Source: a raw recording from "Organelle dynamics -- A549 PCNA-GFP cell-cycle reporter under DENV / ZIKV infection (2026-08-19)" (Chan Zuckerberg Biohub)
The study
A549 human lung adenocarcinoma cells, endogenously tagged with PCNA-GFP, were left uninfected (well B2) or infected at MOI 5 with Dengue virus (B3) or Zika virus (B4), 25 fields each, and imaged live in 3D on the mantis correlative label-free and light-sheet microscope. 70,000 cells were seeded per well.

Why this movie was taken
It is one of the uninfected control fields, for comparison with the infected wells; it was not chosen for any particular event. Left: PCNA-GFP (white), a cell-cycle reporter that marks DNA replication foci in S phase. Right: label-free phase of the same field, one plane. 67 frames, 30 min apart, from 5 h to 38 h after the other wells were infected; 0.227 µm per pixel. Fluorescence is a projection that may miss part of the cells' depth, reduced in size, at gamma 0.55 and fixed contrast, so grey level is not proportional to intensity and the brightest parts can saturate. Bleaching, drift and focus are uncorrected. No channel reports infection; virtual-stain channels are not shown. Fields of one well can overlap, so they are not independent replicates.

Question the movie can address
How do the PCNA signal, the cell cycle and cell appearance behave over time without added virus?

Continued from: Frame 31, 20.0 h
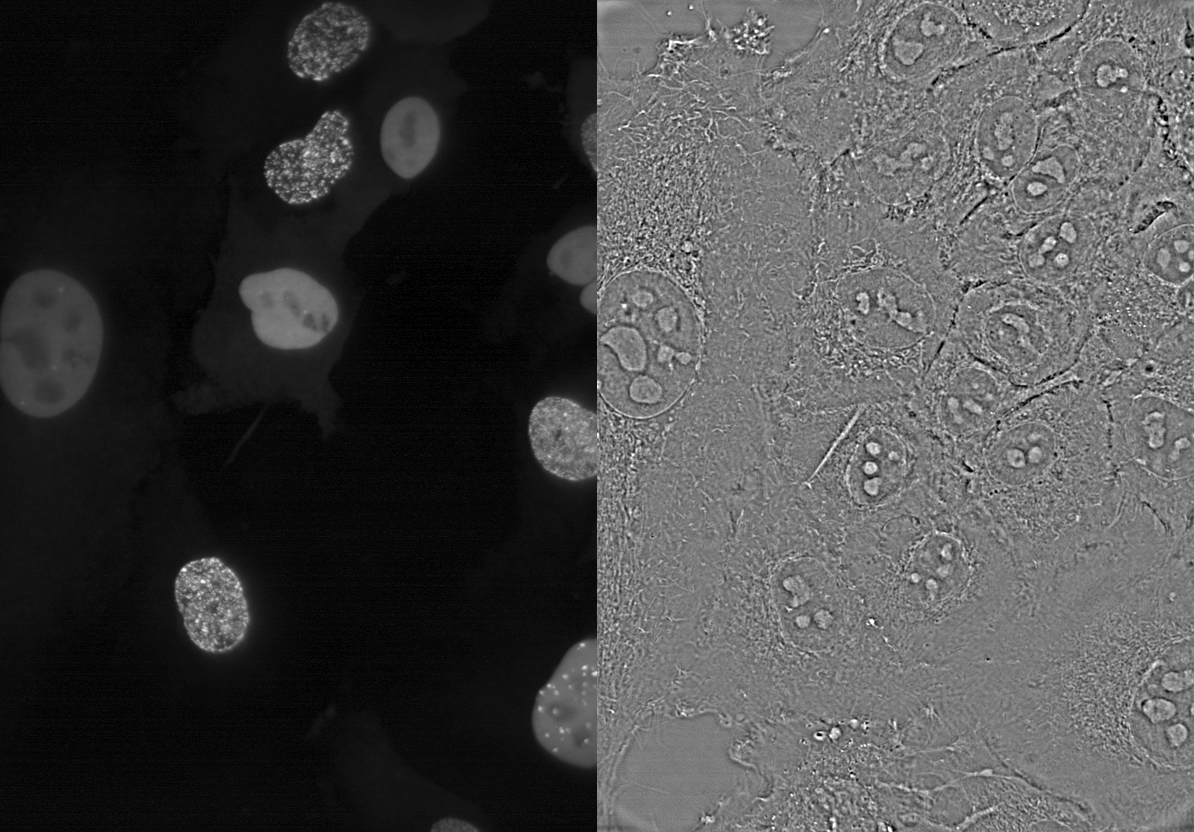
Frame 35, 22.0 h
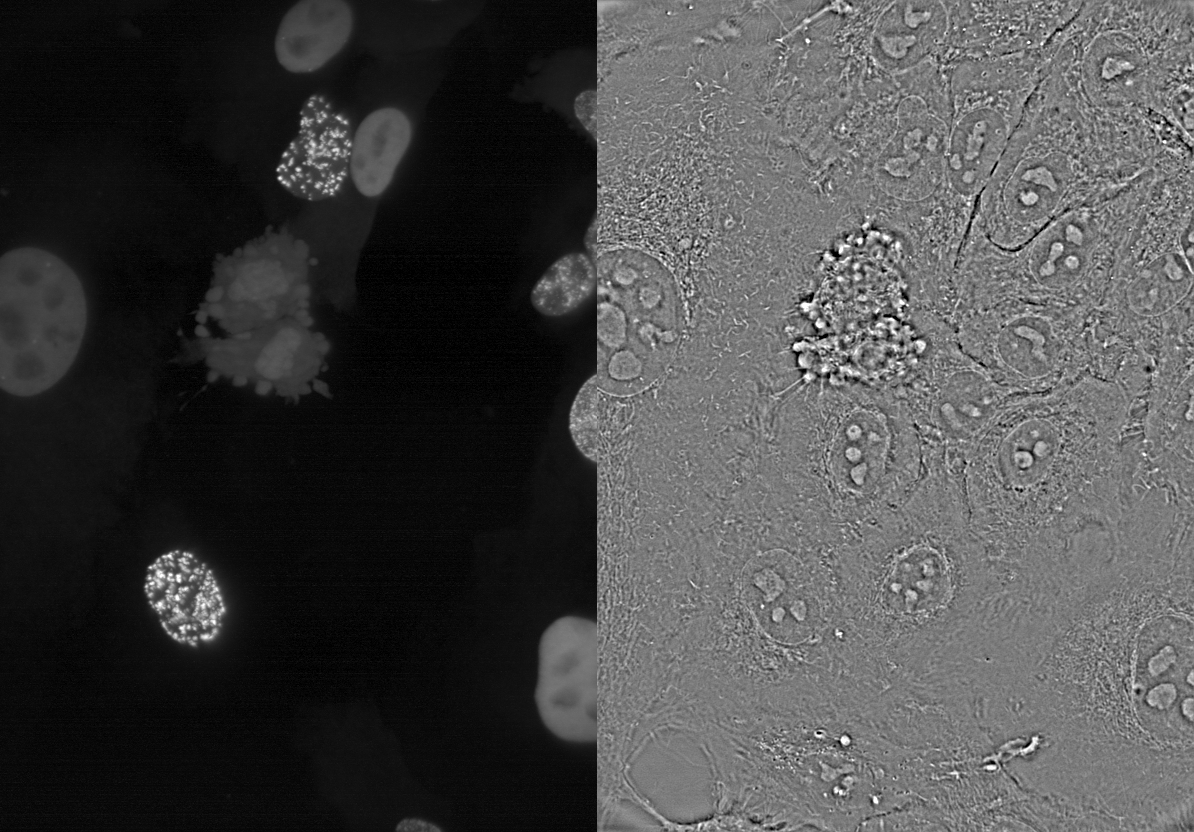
The central cell has passed from S phase through division. It stays in G2 until 20.5 h, so G2 lasted about 4 h. By 21.0 h it contracts on retraction fibres and PCNA fills the whole cell, evidence of nuclear envelope breakdown. It is elongated with blebbing ends at 21.5 h, probably anaphase, and by 22.0 h two blebbing daughters are re-forming nuclei that reconcentrate PCNA. The blebs probably reflect cortical contractility during mitotic exit, rather than death.

The uppermost nucleus ends S phase after about 15.5–16 h, one of the few S phases here with both ends observed: its foci thin out by 21.5 h and PCNA is smooth at 22.0 h, indicating G2. The large lower-right nucleus lost its foci by 20.5 h, supporting its S-phase exit. The budded nucleus now has separate bright foci, nearing late S, while the small lower one has coarser clusters, mid to late S.

At the right edge, two adjacent smooth nuclei both form foci between 21.0 and 21.5 h. Their near-simultaneous S-phase entry would suit sister cells, though their division was not seen. The upper-edge and large nuclei remain diffuse.

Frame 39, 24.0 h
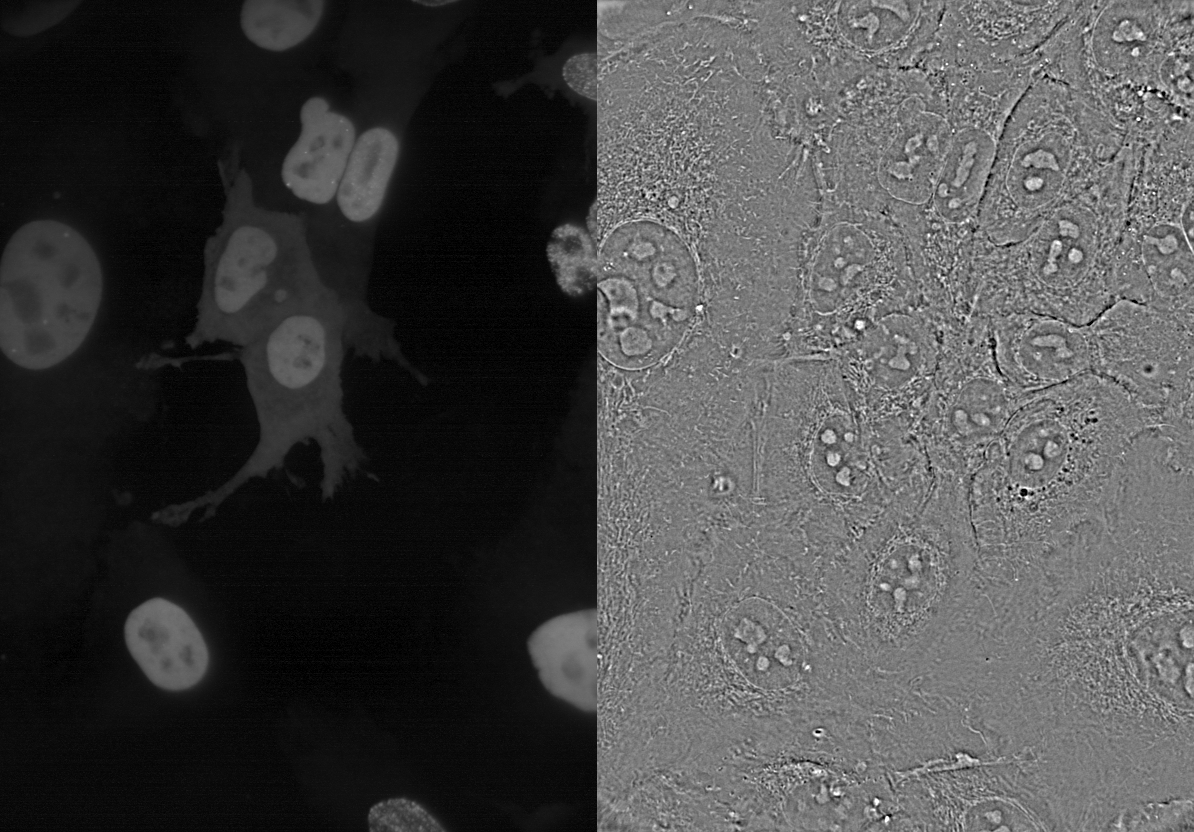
Two more cells finish copying their DNA. In the small lower nucleus, PCNA foci fuse into larger, brighter clusters by 22.5 h; by 23.0 h only a few remain near nucleoli and the rim over diffuse PCNA, and by 23.5 h nearly all are gone. The budded nucleus follows almost in step. Both are now in G2. The fast ending again suggests that late heterochromatin forks terminate close together, releasing their clamps. The small lower cell's S phase lasted about 16–16.5 h and the budded cell's at least 18 h, much longer than the final clearing.

The central cell's daughters are rebuilding as G1 cells. Blebbing stops by 22.5 h as they spread, then the nuclei sharpen and regain PCNA and nucleoli, supporting mitotic exit over death. PCNA still in their cytoplasm suggests import is incomplete. They extend processes, one briefly fanning into a lamella at 23.5 h. A small PCNA-bearing body beside the upper daughter's nucleus may be a micronucleus.

The paired right-edge nuclei keep their foci; the upper-edge and large nuclei stay diffuse. In the crowded group, an untagged cell begins to collect small dark vesicles around its nucleus.

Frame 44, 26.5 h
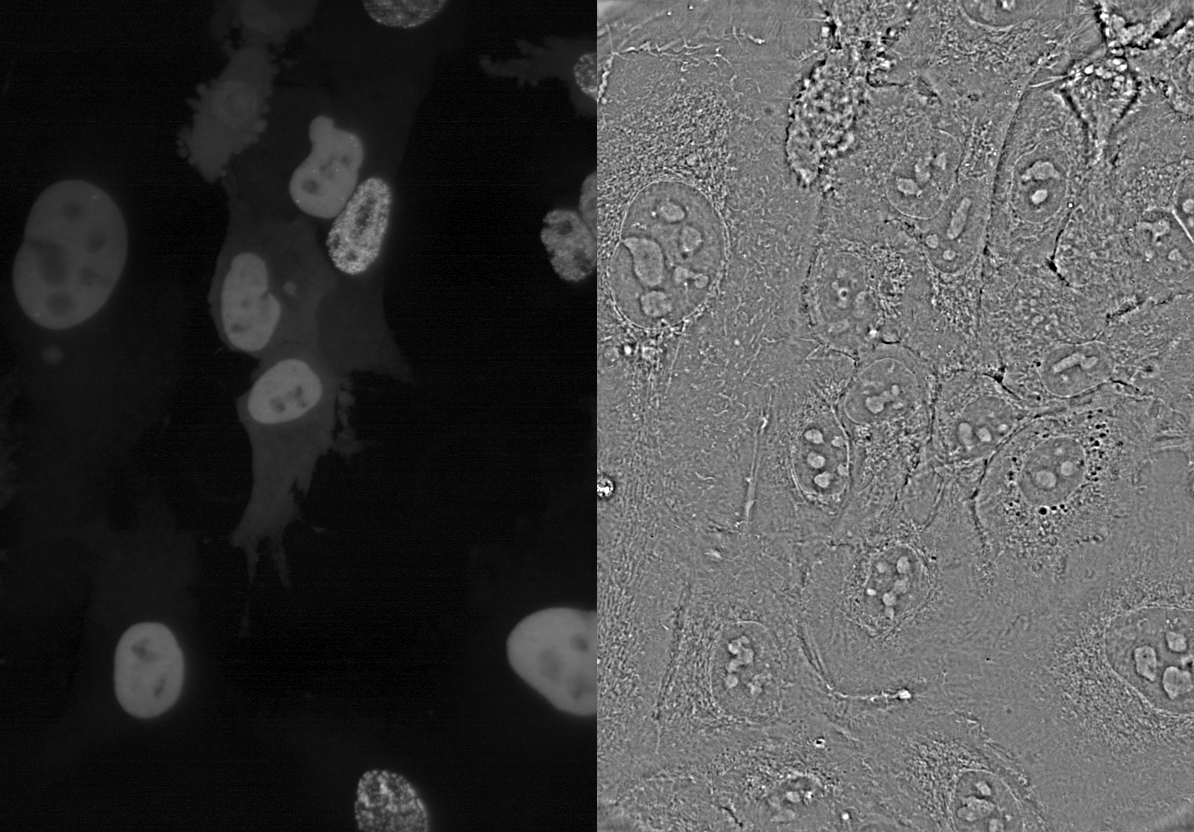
The upper-edge cell, now beside the budded nucleus, has finally entered S phase. Its PCNA is smooth at 24.0 h but has gathered into bright foci by 24.5 h, becoming finer and more evenly spread by 26.5 h, as in the lower-right daughter. About 17 h after its mitosis, this shows a long G1 rather than the lasting quiescence I raised; G1 here varies more than twofold.

The uppermost nucleus leaves G2 after roughly 3–3.5 h. PCNA fills its whole cell at 25.5 h, implying nuclear envelope breakdown; the cell contracts, and by 26.5 h two blebbing masses suggest cytokinesis. In the crowded group, a cell without visible PCNA-GFP loses its nucleoli by 25.5 h and separates two chromosome plates at 26.0 h, a clear anaphase. A second untagged cell just above it loses its nucleus by 26.0 h, then contracts and blebs at 26.5 h, so it is probably dividing too.

The bottom-edge nucleus coarsens its foci, probably advancing through S. The central daughters remain in G1, with the possible micronucleus persisting. The budded and small lower nuclei stay in G2, and the large one is still diffuse.

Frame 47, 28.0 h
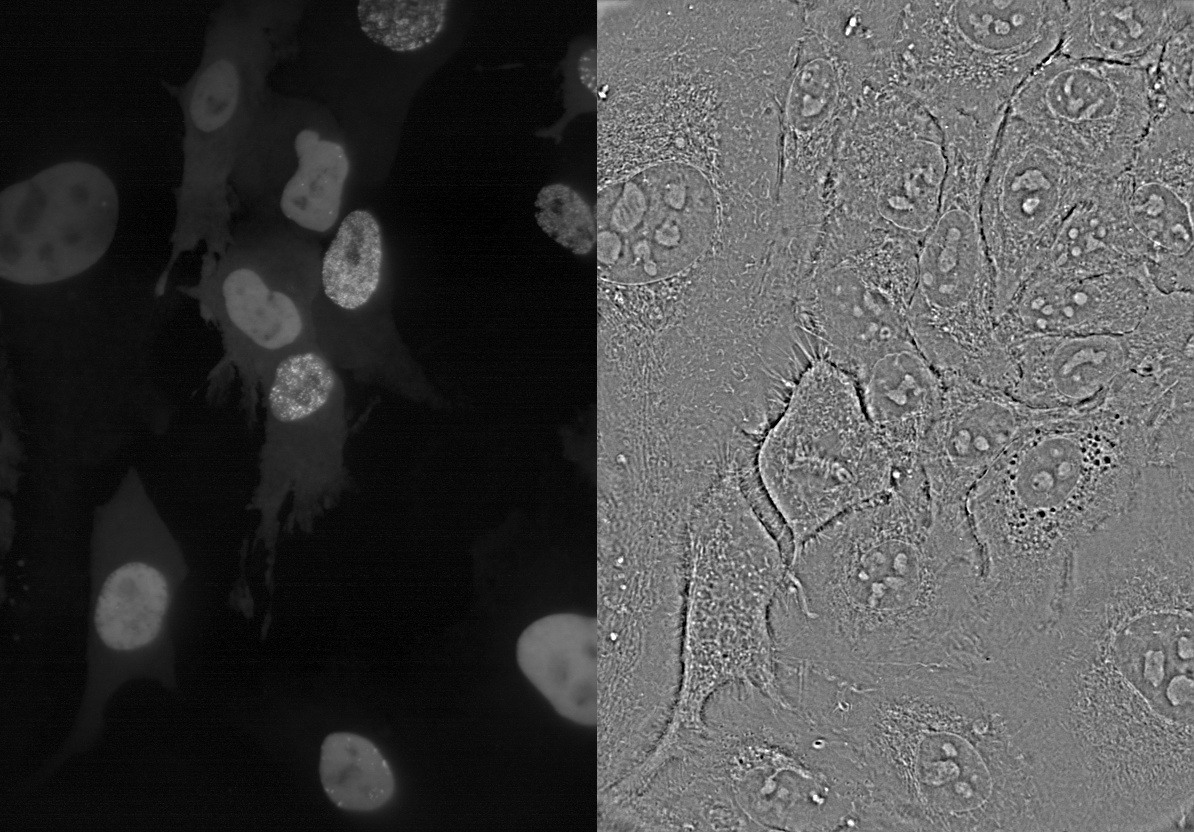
One daughter of the central cell has entered S phase while its sister stays in G1. The lower daughter's PCNA turns faintly granular at 27.5 h and gathers into bright foci by 28.0 h, about 6 h after division. Its G1 is close to that of the earlier lower-right daughter and far below the 17 h of the upper-edge cell, which is still replicating. In the sister, the small PCNA-bearing body is separate at 27.5 h but not at 28.0 h; it may now lie against the nucleus or have lost its PCNA.

The bottom-edge nucleus finishes S phase. Its foci are large and bright at 27.5 h, but by 28.0 h only a few remain at the rim over diffuse PCNA, again a fast ending.

The small lower nucleus, in G2 for about 4.5 h, is probably in prophase: the cell contracts and nuclear PCNA becomes mottled, perhaps excluded by condensing chromatin, yet stays nuclear, so the envelope seems intact. Beside it, a cell without visible PCNA-GFP loses its nucleoli, then contracts on retraction fibres around plate-like chromosomes, indicating mitosis.

The uppermost cell's visible daughter respreads and re-forms its nucleus, confirming mitotic exit. The untagged cell that blebbed at 26.5 h has likewise given two nuclei.

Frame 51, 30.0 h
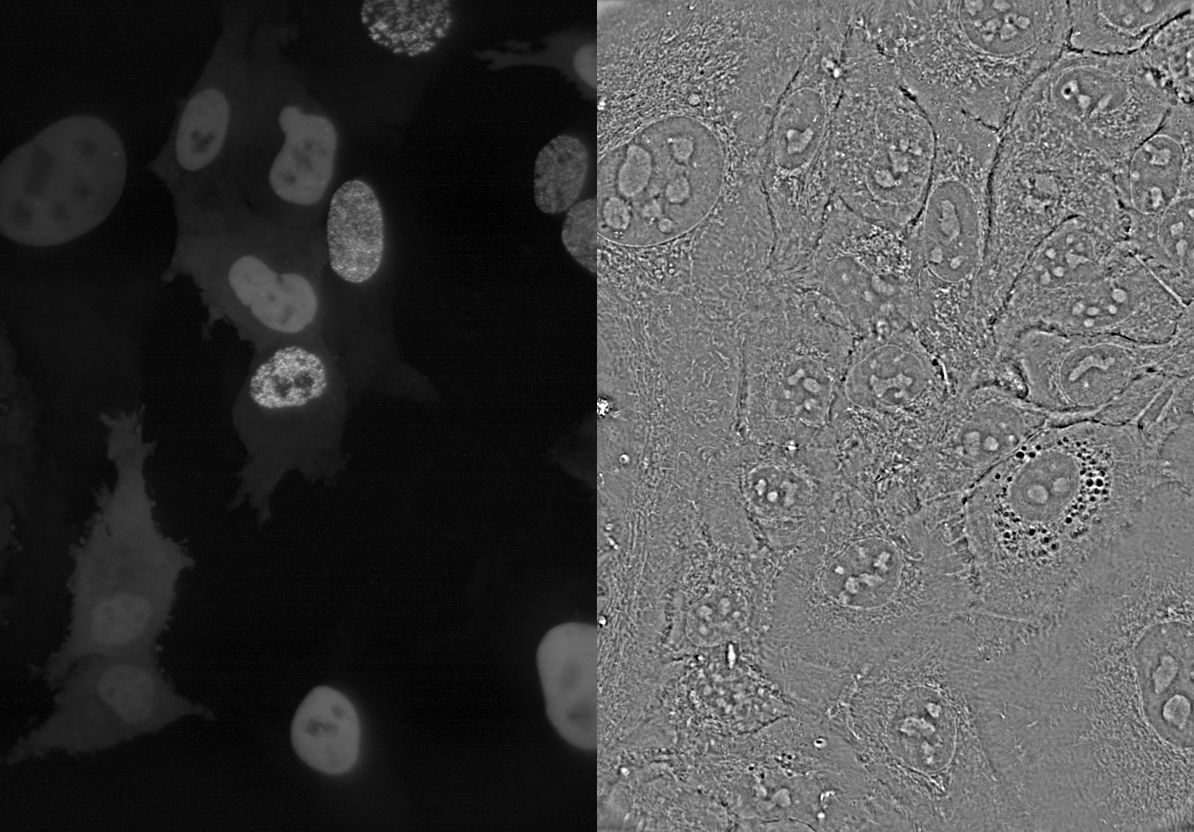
The small lower cell divides, confirming the suspected prophase. By 28.5 h it is a rounded ball with a clear metaphase plate, and its PCNA has spread through the whole cell, so the envelope has broken down after roughly 4.5–5 h of G2. Two blebbing daughters follow at 29.0 h. By 29.5–30.0 h they respread with faint PCNA-positive nuclei, import probably still incomplete. The neighbouring cell without visible PCNA-GFP separated its chromosomes soon after 28.0 h, giving two small nuclei with nucleoli by 29.0 h.

The central cell's lower daughter keeps replicating: its foci brighten around clear nucleoli, supporting S-phase entry, while its sister is still smooth about 8 h after division, its nucleus now deeply notched into two lobes and no separate body visible. The bottom-edge nucleus loses its last foci by 28.5 h and is in G2, and a tagged cell at the upper right edge does the same.

G2 length also varies: the budded nucleus has stayed smooth about 6.5 h and the large lower-right one about 9.5 h, suggesting delay or arrest. In the crowded group, one unlabelled cell's nucleoli fade at 30.0 h, possibly prophase.

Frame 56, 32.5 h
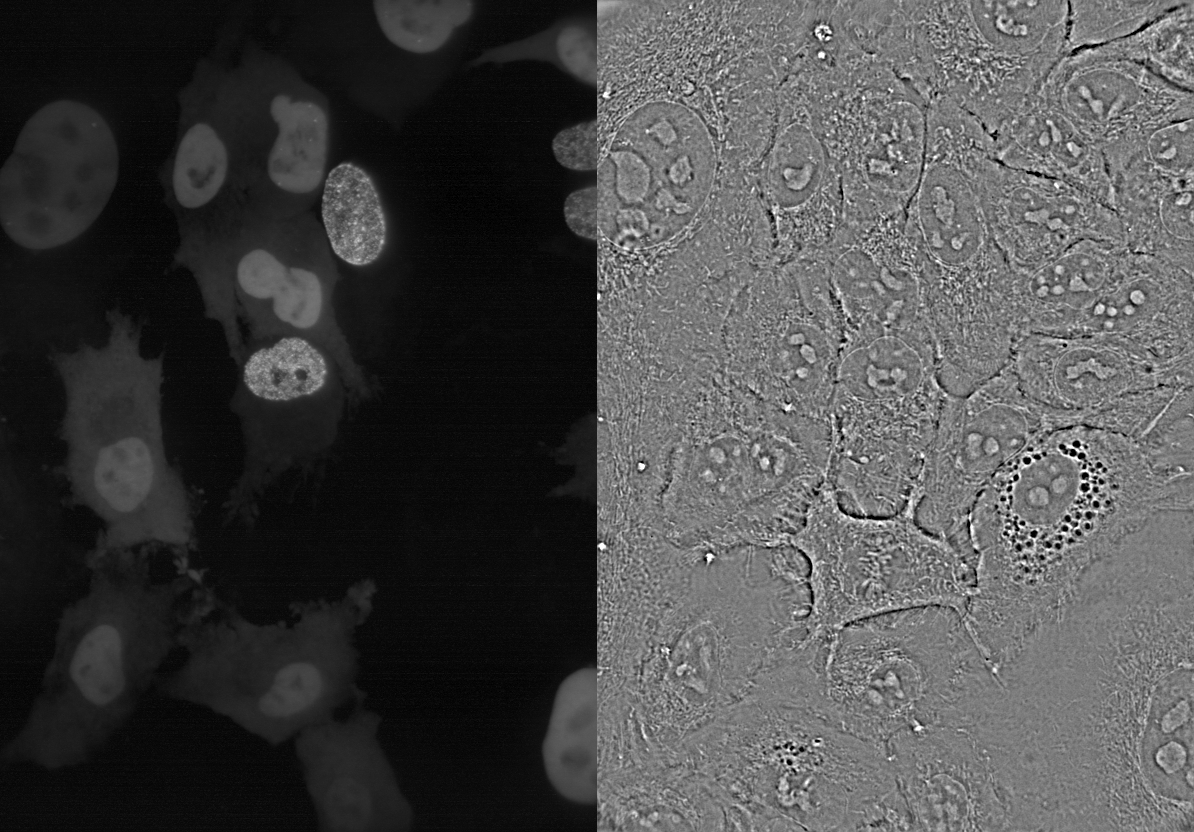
The bottom-edge cell divides after the shortest G2 seen here. It lost its last PCNA foci by 28.5 h; at 30.5 h its nucleus turns mottled and ragged as the cell contracts, and by 31.0 h PCNA fills a blebbing, elongated cell, so the envelope has broken down after only 2–2.5 h. Two masses respread from 31.5 h, and by 32.5 h a PCNA-positive nucleus has re-formed in the visible upper daughter. The budded nucleus, by contrast, stays in G2 at about 9 h.

In the crowded group, the unlabelled cell suspected of prophase did divide: it contracts at 30.5 h and leaves two nuclei with nucleoli. Another unlabelled cell nearby loses its nucleoli by 32.0 h, then contracts on retraction fibres, probably entering mitosis.

The top-edge nucleus ends S phase, its large foci clearing between 31.0 and 31.5 h. The small lower cell's daughters recover nuclear PCNA as G1 cells. The central cell's lower daughter replicates with finer foci; its sister remains smooth at 10.5 h.

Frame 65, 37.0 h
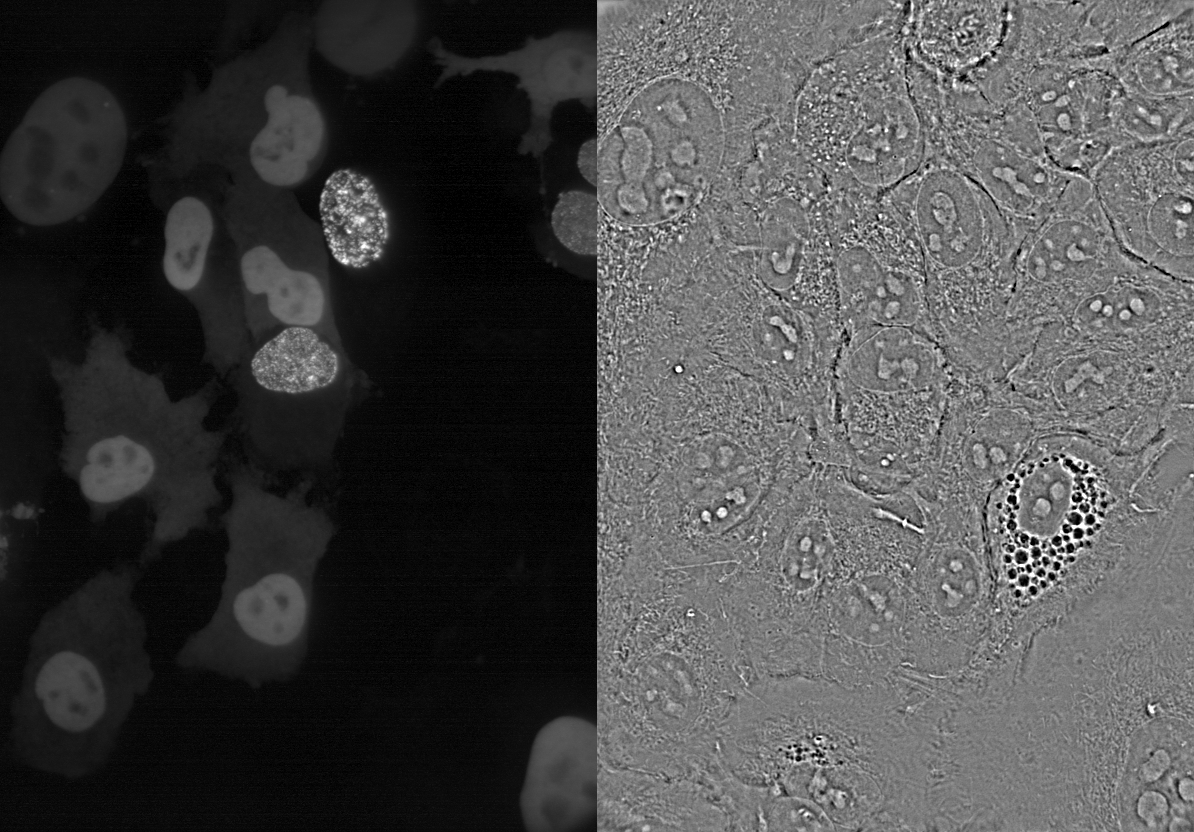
The population keeps cycling without virus, but at very different paces. The unlabelled cell suspected of entering mitosis did divide: it cleaves at 33.0 h, and by 34.0 h two respread daughters have nucleoli. The tagged cell at the upper right edge leaves G2 after about 4.5 h: it is a ball with dispersed PCNA at 33.0 h and blebs at 33.5 h, and by 37.0 h a spreading cell there has a nucleus regaining PCNA, as in mitotic exit. The top-edge cell follows after about 5 h of G2; its smooth PCNA nucleus persists at 36.0 h, but by 37.0 h the cell has rounded and PCNA is dim and diffuse, as expected after envelope breakdown.

The upper-edge cell, about 12.5 h into S, gathers its fine foci into fewer, brighter ones by 37.0 h, probably shifting to heterochromatin replication. The central cell's lower daughter remains finely granular at 9 h, while its sister has formed no foci at 15 h. The budded nucleus stays smooth about 13.5 h after S, strengthening the case for G2 delay or arrest.

Young G1 daughters concentrate PCNA into enlarging nuclei and migrate, with no replication foci yet. In the untagged cell that began collecting dark vesicles at about 23 h, a different cell from the droplet-bearing one at 5.0 h, the vesicles multiply, grow and press around the nucleus, perhaps through vacuole swelling and fusion or lipid storage; no added virus is needed.

